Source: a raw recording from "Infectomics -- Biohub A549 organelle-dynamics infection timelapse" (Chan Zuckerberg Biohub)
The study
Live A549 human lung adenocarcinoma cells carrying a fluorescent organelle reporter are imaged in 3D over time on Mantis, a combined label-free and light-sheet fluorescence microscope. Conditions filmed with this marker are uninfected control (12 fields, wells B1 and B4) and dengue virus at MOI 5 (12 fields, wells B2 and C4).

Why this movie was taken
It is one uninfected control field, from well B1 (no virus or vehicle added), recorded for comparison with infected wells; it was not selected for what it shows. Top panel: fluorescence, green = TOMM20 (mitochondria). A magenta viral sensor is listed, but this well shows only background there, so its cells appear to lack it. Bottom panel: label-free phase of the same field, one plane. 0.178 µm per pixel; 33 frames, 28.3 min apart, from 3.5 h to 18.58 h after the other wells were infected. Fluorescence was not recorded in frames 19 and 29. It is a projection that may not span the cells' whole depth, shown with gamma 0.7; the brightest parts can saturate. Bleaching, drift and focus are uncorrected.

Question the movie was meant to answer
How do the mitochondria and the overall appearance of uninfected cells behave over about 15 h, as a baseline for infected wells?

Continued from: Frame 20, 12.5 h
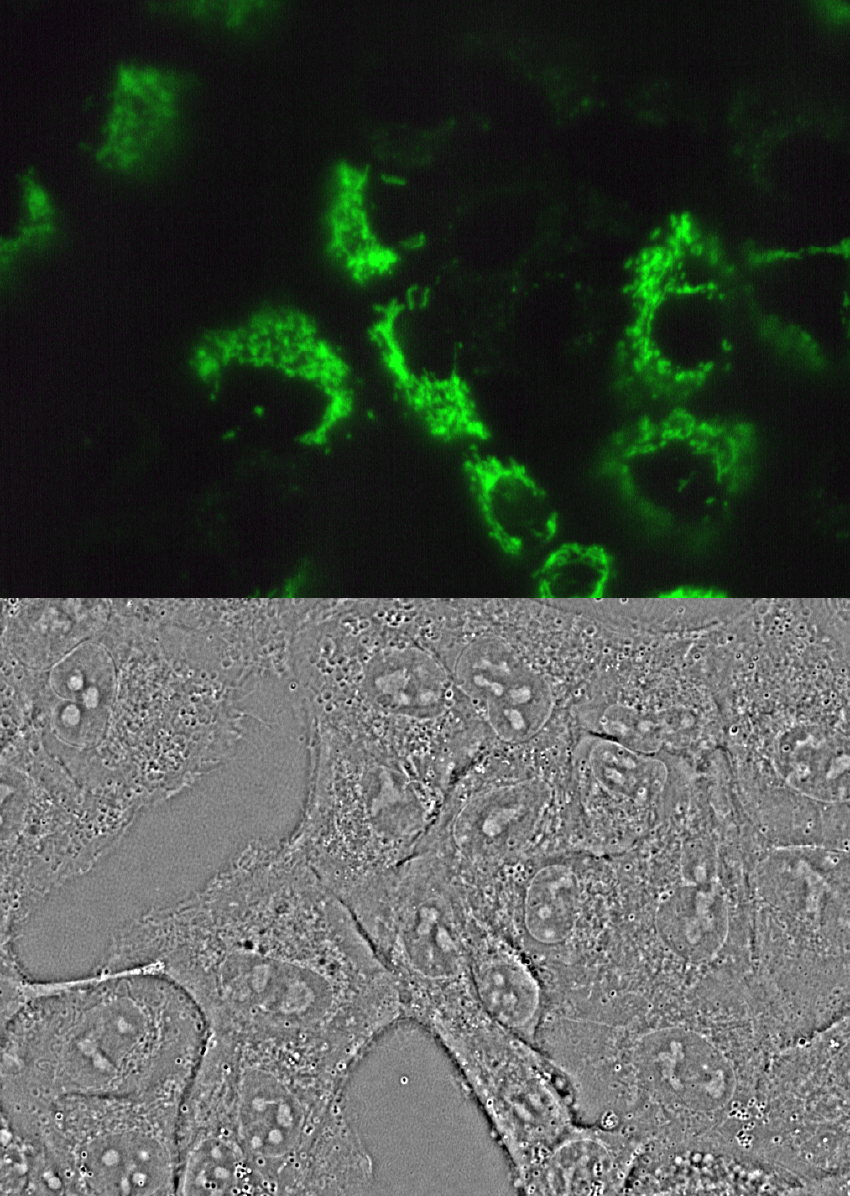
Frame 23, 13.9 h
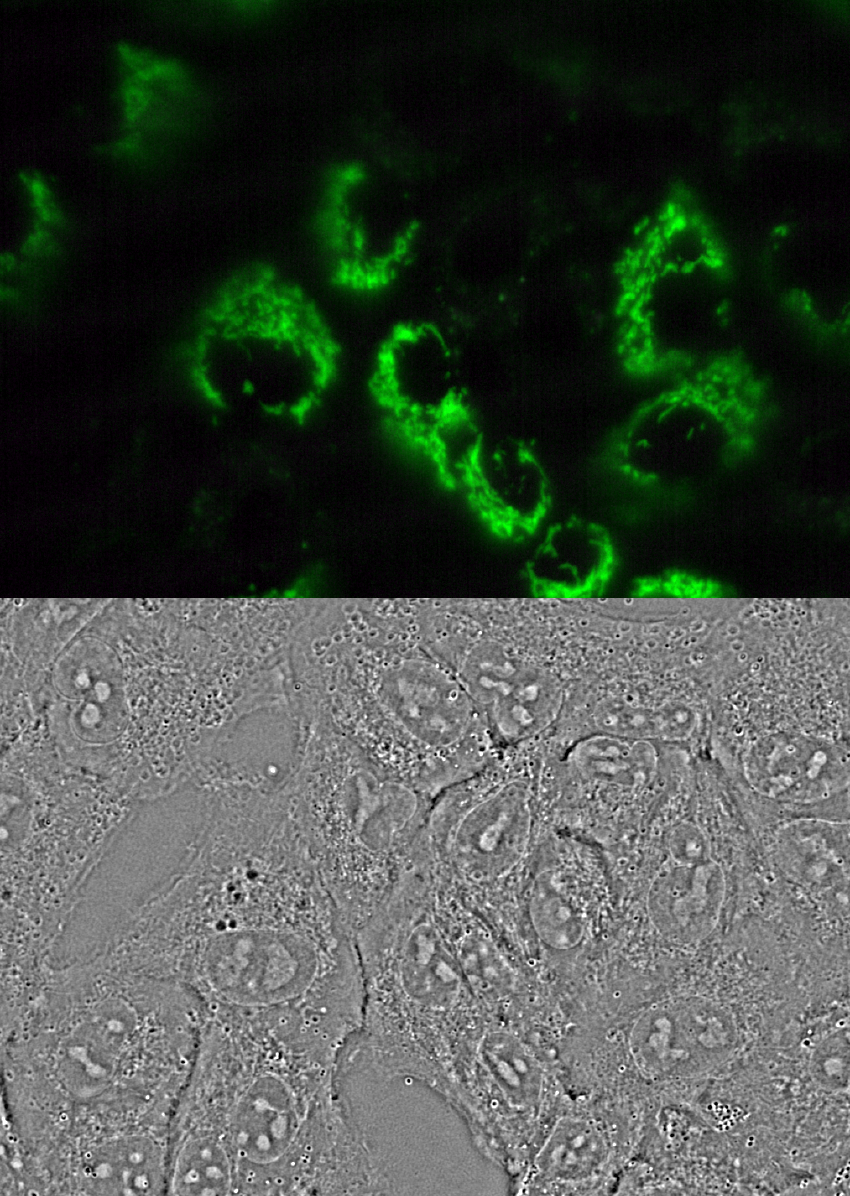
The islands are closing their remaining gap by crawling over bare substrate. By 12.9 h a ruffled protrusion has crossed the enclosed patch and split it in two. The ruffle is gone by 13.9 h and thin cytoplasm has narrowed both remnants, probably through branched-actin spreading after the opposing margins touched. The lower gap shrinks only slightly, from its upper tip.

The latest daughters now look like settled interphase cells, with flat oval nuclei and distinct nucleoli. Their mitochondria pass through long threads at 12.9 h before forming cups around the nuclei, which suggests post-mitotic fusion, although focus also affects apparent length. The band in the earlier bright daughter curls around its nucleus, and the lower-left cell's cap becomes a nearly complete ring.

The right-hand cell's small nuclear compartment, present since the first frame, is now clearly outlined by mitochondria, with a bar of them between it and the main nucleus. This fits a nearly or fully separate body, a large micronucleus or deeply constricted lobe, but mitochondria passing above or below the junction could look the same. The compartment has lasted more than 10 h in a cell that otherwise looks healthy. General fragmentation is still absent.

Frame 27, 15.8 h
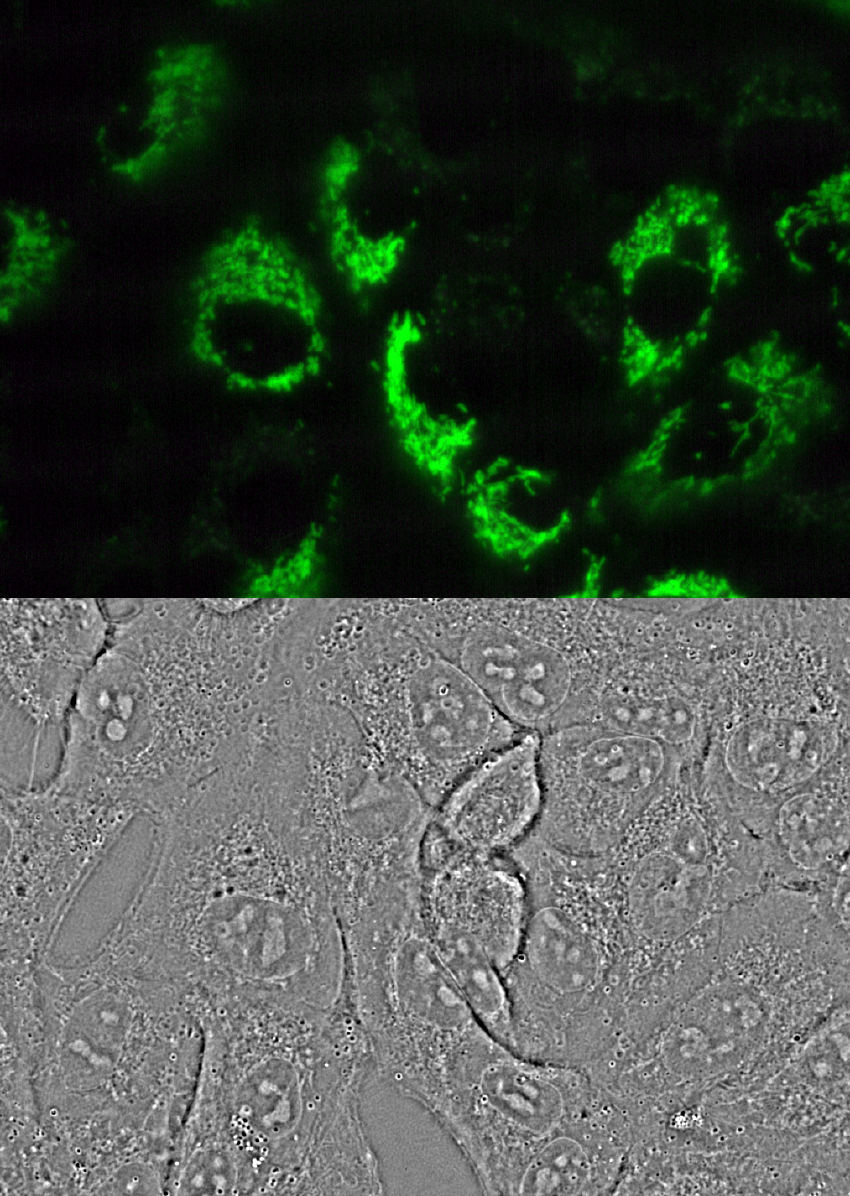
Proliferation continues inside the joined island: a weakly labelled central cell is still flat at 14.8 h, thickens into a dome by 15.3 h and is two phase-dense daughters by 15.8 h. Anaphase and cytokinesis therefore probably fell within the last half hour. A small lobe beside the cleft may be a cortical bleb. Faint TOMM20 puncta over the lower daughter suggest scattered mitochondria, though the label is too weak to judge their shape.

A brighter cell at the right edge, partly outside the field, probably divides too. Its large nucleus, clear at 14.3 h, is gone at 14.8 h, when its mitochondria lie as short pieces in two groups. By 15.3 h the groups are separated by folded, retracting margins, and by 15.8 h two smaller nuclei stand in its place, with some mitochondria threaded around the upper one. At the upper-left edge, another cell's nuclear outline fades at 15.3 h, and by 15.8 h the cell has drawn in, exposing substrate crossed by a retraction fibre. Mitotic rounding is likely but not yet proven.

Elsewhere, spreading seals the smaller remnant of the split gap by 14.8 h and narrows the larger to a slit. The first division's bright daughter uncurls its mitochondria into a compact crescent, while a right-hand cell fans out long threads, consistent with microtubule-based transport. The small nuclear compartment persists.

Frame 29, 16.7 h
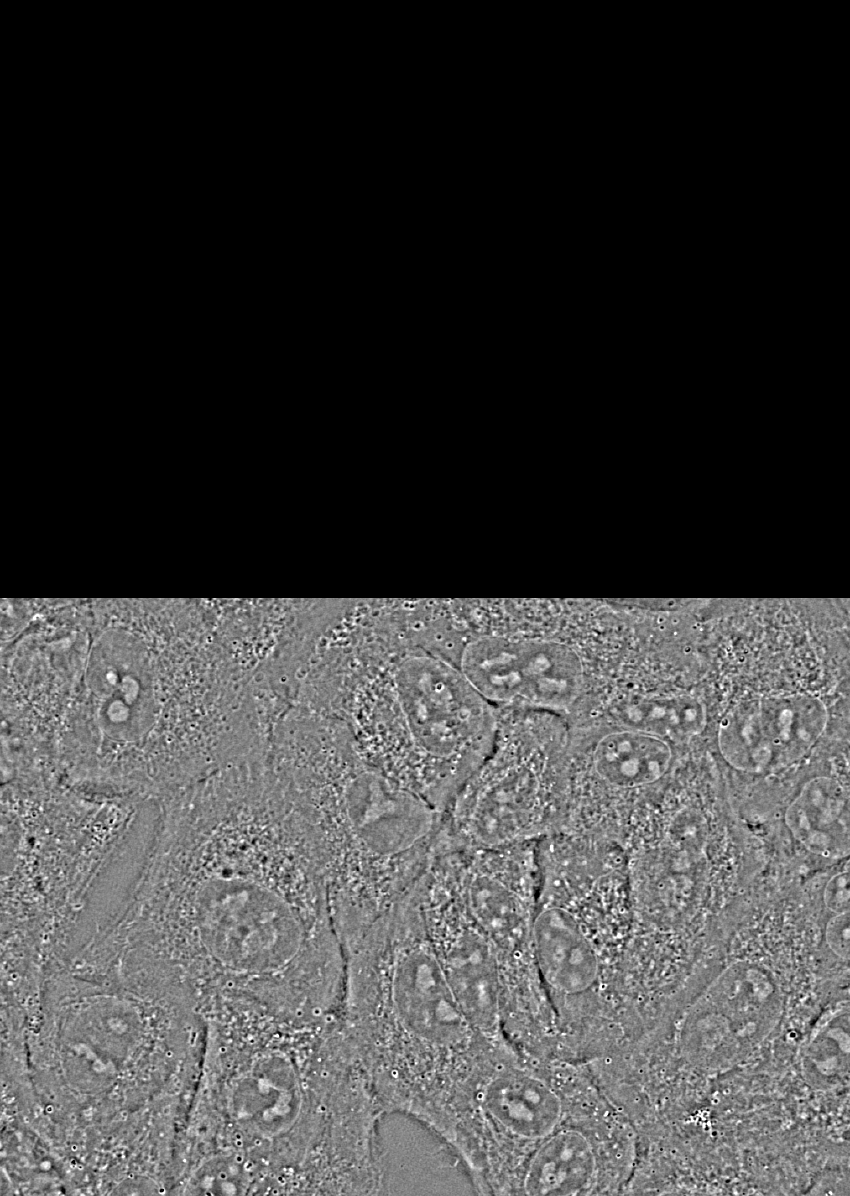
The central daughters are rapidly leaving mitosis: their phase-dense, domed bodies have flattened by 16.2 h, and by 16.7 h both show nuclei with developing nucleoli amid granular cytoplasm. Relaxing cortical tension and renewed adhesion probably drive this re-spreading, as in the earlier divisions. At 16.2 h faint TOMM20 traces the upper daughter's nucleus and lies in patches around the lower one, so both probably inherited mitochondria.

At the upper-left edge, cytoplasm re-covers the substrate exposed at 15.8 h, and by 16.7 h a nucleus with elongated nucleoli has reappeared where the outline had faded. That sequence fits a division with its other half outside the field, although a second daughter was not seen. A further cell at the top edge is thick and sharply bordered until 16.2 h, then flat.

Thin margins also keep advancing into the two remaining gaps, narrowing the slit and lowering the top of the lower gap. At 16.2 h the first division's daughter keeps its crescent, while mitochondria in the cell below close further around the nucleus. In the right-hand cell with the small nuclear compartment, the nucleoli and nuclear outlines blur by 16.7 h while neighbouring nuclei stay sharp, so it may be entering prophase. Mitochondria cannot be assessed at 16.7 h because fluorescence was not recorded.

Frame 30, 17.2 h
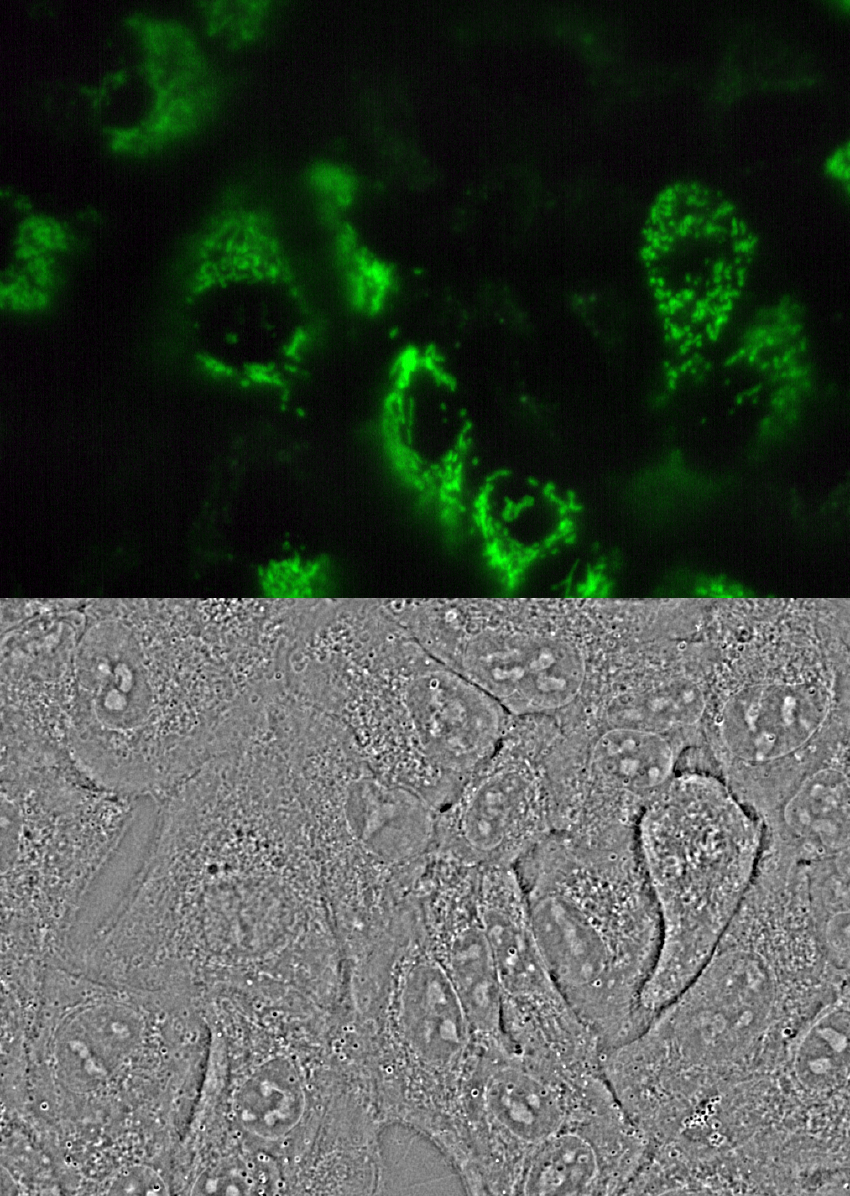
The right-hand cell that carries the small nuclear compartment is probably in mitosis. At 16.7 h it was flat, with a faint elongated nucleus and the small body still beside it; by 17.2 h it has drawn in to a thick teardrop with a sharp, phase-dense boundary, and neither nuclear outline remains. Coarse central clumps may be condensed chromosomes; whether the small body's DNA has joined them cannot be seen without a DNA label. Its TOMM20-marked mitochondria, which had ringed both compartments, are separate short rods and dots spread through the body around a dark centre, much as in the first division. Cortical actomyosin contraction and Drp1-driven fission probably produce this pattern. The narrow lower end suggests incomplete rounding, perhaps prometaphase; stress-induced retraction remains possible until the cell divides.

Such scattering is confined to this cell. Its bright neighbours keep tubules around their nuclei: one has long threads along the nuclear flank, and another has a short branched cluster lying over or folded into its nucleus. So locally fragmented mitochondria in a contracted cell need not signal infection. In the lower-left cell, nucleoli are no longer distinct although its mitochondria still cap the nucleus. The slit and lower gap between cells change little.

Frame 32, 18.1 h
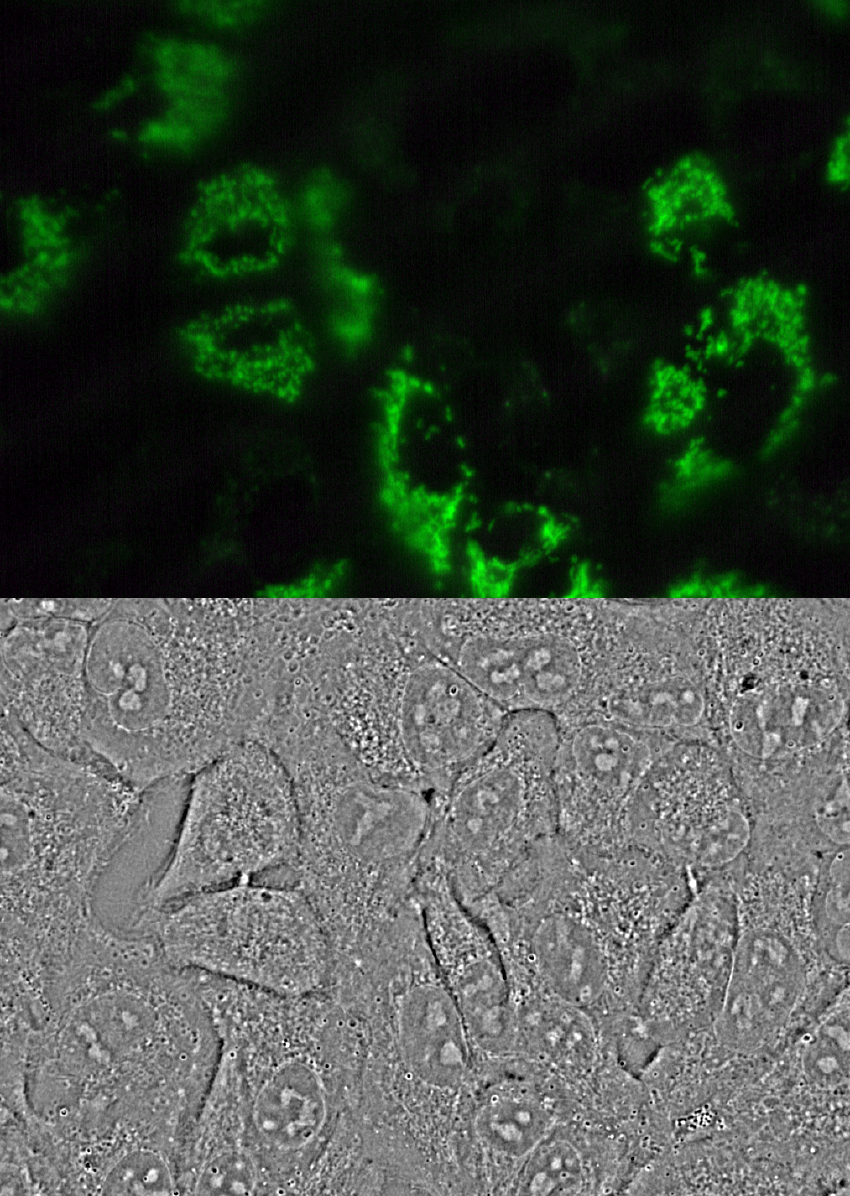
Two bright cells complete mitosis in this interval. The right-hand teardrop cell has split into two round daughters by 17.6 h, ruling out simple retraction. Each carries short TOMM20-marked rods; by 18.1 h both have flattened and their mitochondria are denser and more connected, suggesting early fusion, though crowding and blur could mimic it.

The left-hand cell with the ring of mitochondria rounds into an oval held by retraction fibres at 17.6 h, its mitochondria scattered as short pieces. By 18.1 h it has become two daughters with similar shares of mitochondria. Its mottled nucleus without clear nucleoli at 17.2 h was probably already in prophase. Both pairs remain linked by short phase-bright strands, probably midbody bridges awaiting abscission.

The left cell's rounding reopens the neighbouring slit, while cytoplasm now covers the lower gap within the field. The small cell's mitochondrial cluster over its nucleus is gone by 18.1 h, so it was mobile or has left focus.

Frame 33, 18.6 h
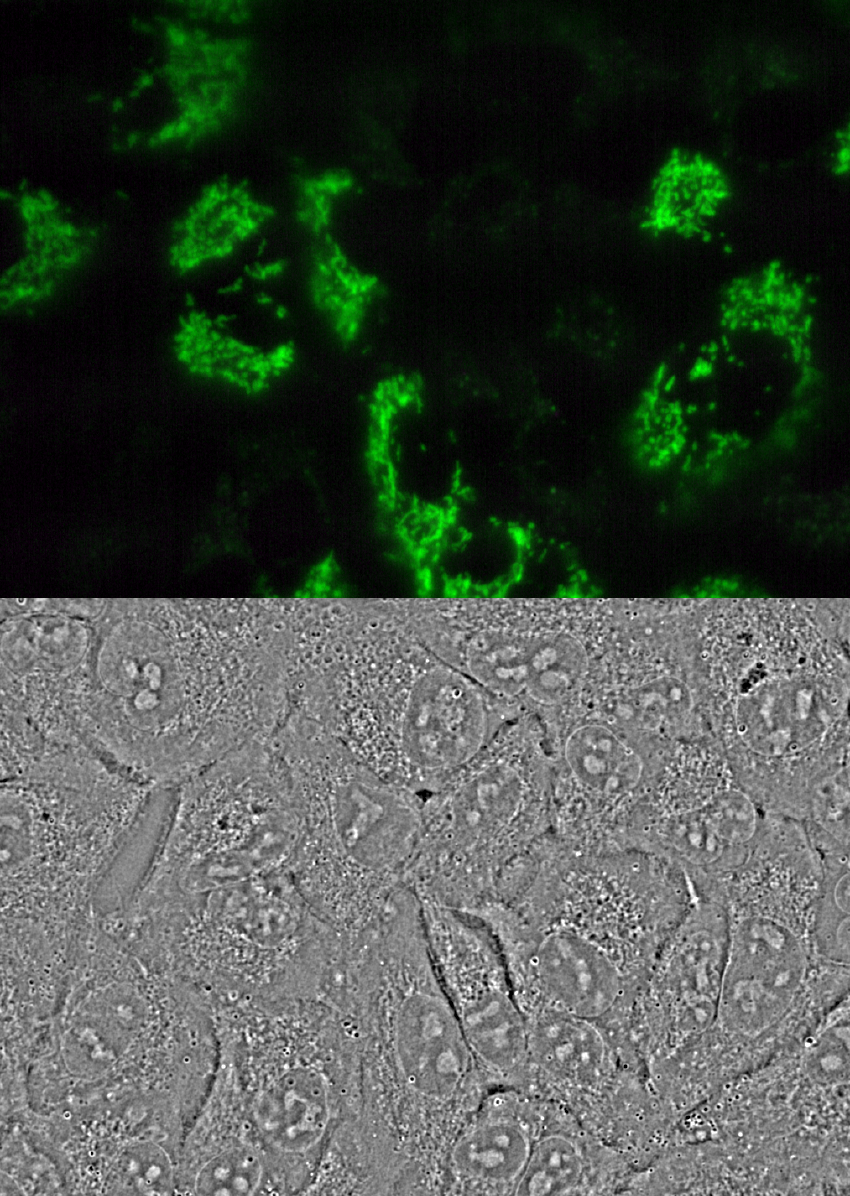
Both new daughter pairs are re-entering interphase, and their mitochondria become polarised as the nuclei re-form. In the left pair, the thick, phase-dense borders have flattened within half an hour, and elongated nucleoli now mark nuclei lying close to the old division plane. The TOMM20-marked rings have opened into a compact mass and a crescent on the outer sides of these nuclei, leaving a few threads between them, probably through transport on reorganising interphase microtubules. The phase-bright strand between them is no longer seen; abscission is possible, but it may have left focus.

The right pair keeps its strand while its nucleoli become clear. The upper daughter's nucleus appears as two overlapping rounded outlines, so an irregular nucleus may have returned after the mother's small compartment was lost at mitosis, although a folded nucleus would look similar. This daughter holds dense short tubules to one side of the nucleus; the lower still has many separate rods and dots, so recovery is uneven. Threads look clearer in undivided cells too, partly from sharper focus, so fusion is not proven.

Re-spreading narrows the slit again. Over 15 h, these uninfected cells divided, spread and repositioned mitochondria without lasting, general fragmentation.

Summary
These A549 cells form a crawling, dividing epithelial sheet in which mitochondria are repositioned continually and dispersed at mitosis. From 3.5 to 9.2 h, edge cells spread and ruffle while TOMM20-marked tubules and rods shift around nuclei, often toward free margins. The upper-left cells meet the right-hand island by 9.6 h, and by 11.0 h a broad protrusion joins the lower-left island to it. The remaining gaps then shrink to one slit within the field by 18.1 h, probably through actin-driven spreading.

Seven divisions are seen in full or nearly so, with two daughters first visible at about 8.2, 9.2, 9.6, 12.0, 15.8, 17.6 and 18.1 h. An eighth, partly outside the right edge, is probable at about 14.8–15.3 h, and another is possible at the upper-left edge near 15.8 h. Cells round up, split within about half an hour to 1.5 h, and re-spread, mostly within another hour. In three brightly labelled cells (first, right-hand and left-hand divisions), mitochondria scatter as short pieces around a dark centre and both daughters receive a share. The bright cell that divides by 12.0 h instead still has long curved threads at 11.5 h; its later stages were not recorded in fluorescence. Mitochondria then gather into rings or crescents beside the re-forming nuclei. Fission, fusion and microtubule-based transport probably drive this cycle, known from other cells, but individual events are not resolved.

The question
The movie answers partly. Uninfected cells stay healthy in phase over 15 h: they flatten, merge and proliferate, with intact nuclei and nucleoli (3.5, 12.5 and 18.6 h). Mitochondria change position within half an hour but show no lasting, general fragmentation. Rounding with scattered mitochondria is a normal mitotic state (7.7–8.2 and 17.2–18.1 h), so it should not be scored as infection.

The limits are one field, few bright cells, crowded perinuclear clumps, unrecorded fluorescence at 12.0 and 16.7 h, and optical dimming at 5.4 h. TOMM20 does not report membrane potential or ATP production. Differences from dengue infection need the infected wells.

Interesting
1. Mitochondrial recovery differs between sisters. At 18.6 h the right pair's upper daughter has dense short tubules, while the lower keeps many separate rods. Unequal fusion or inheritance is possible, but depth and focus could mimic it; confidence is low. Track sisters in full 3D with photoactivatable matrix GFP, with and without MFN1/2 or Drp1 loss.

2. One right-hand cell carries a small nucleolus-containing compartment beside its nucleus from 3.5 to 16.7 h, bordered by mitochondria, and then divides (17.2–17.6 h). It may be a deep nuclear lobe or large micronucleus, and it did not prevent division. One daughter's nucleus looks two-lobed at 18.6 h, but inheritance of the defect is a guess. The persistence and the division are fairly sure; the identity is not. Lamin and DNA labels would show what it is and where its DNA goes at mitosis, and cGAS imaging would test for rupture and innate sensing, which matters in an infection study.

3. Mitochondrial position did not clearly predict where an edge advanced. In the lower-left edge cell the mitochondria first face the right-hand island (3.5 h), swing toward the upper gap (4.9–6.8 h), and swing back by 9.6 h, before the sheet extends toward that island by 11.0 h. They turn up again by 12.5 h, just before a protrusion crosses the upper gap by 12.9 h. Orientation may follow or prepare protrusion, but with one cell and two free margins confidence is low. Image centrosome and microtubules in many edge cells, then perturb Miro1 or kinesin-1 and measure protrusion.

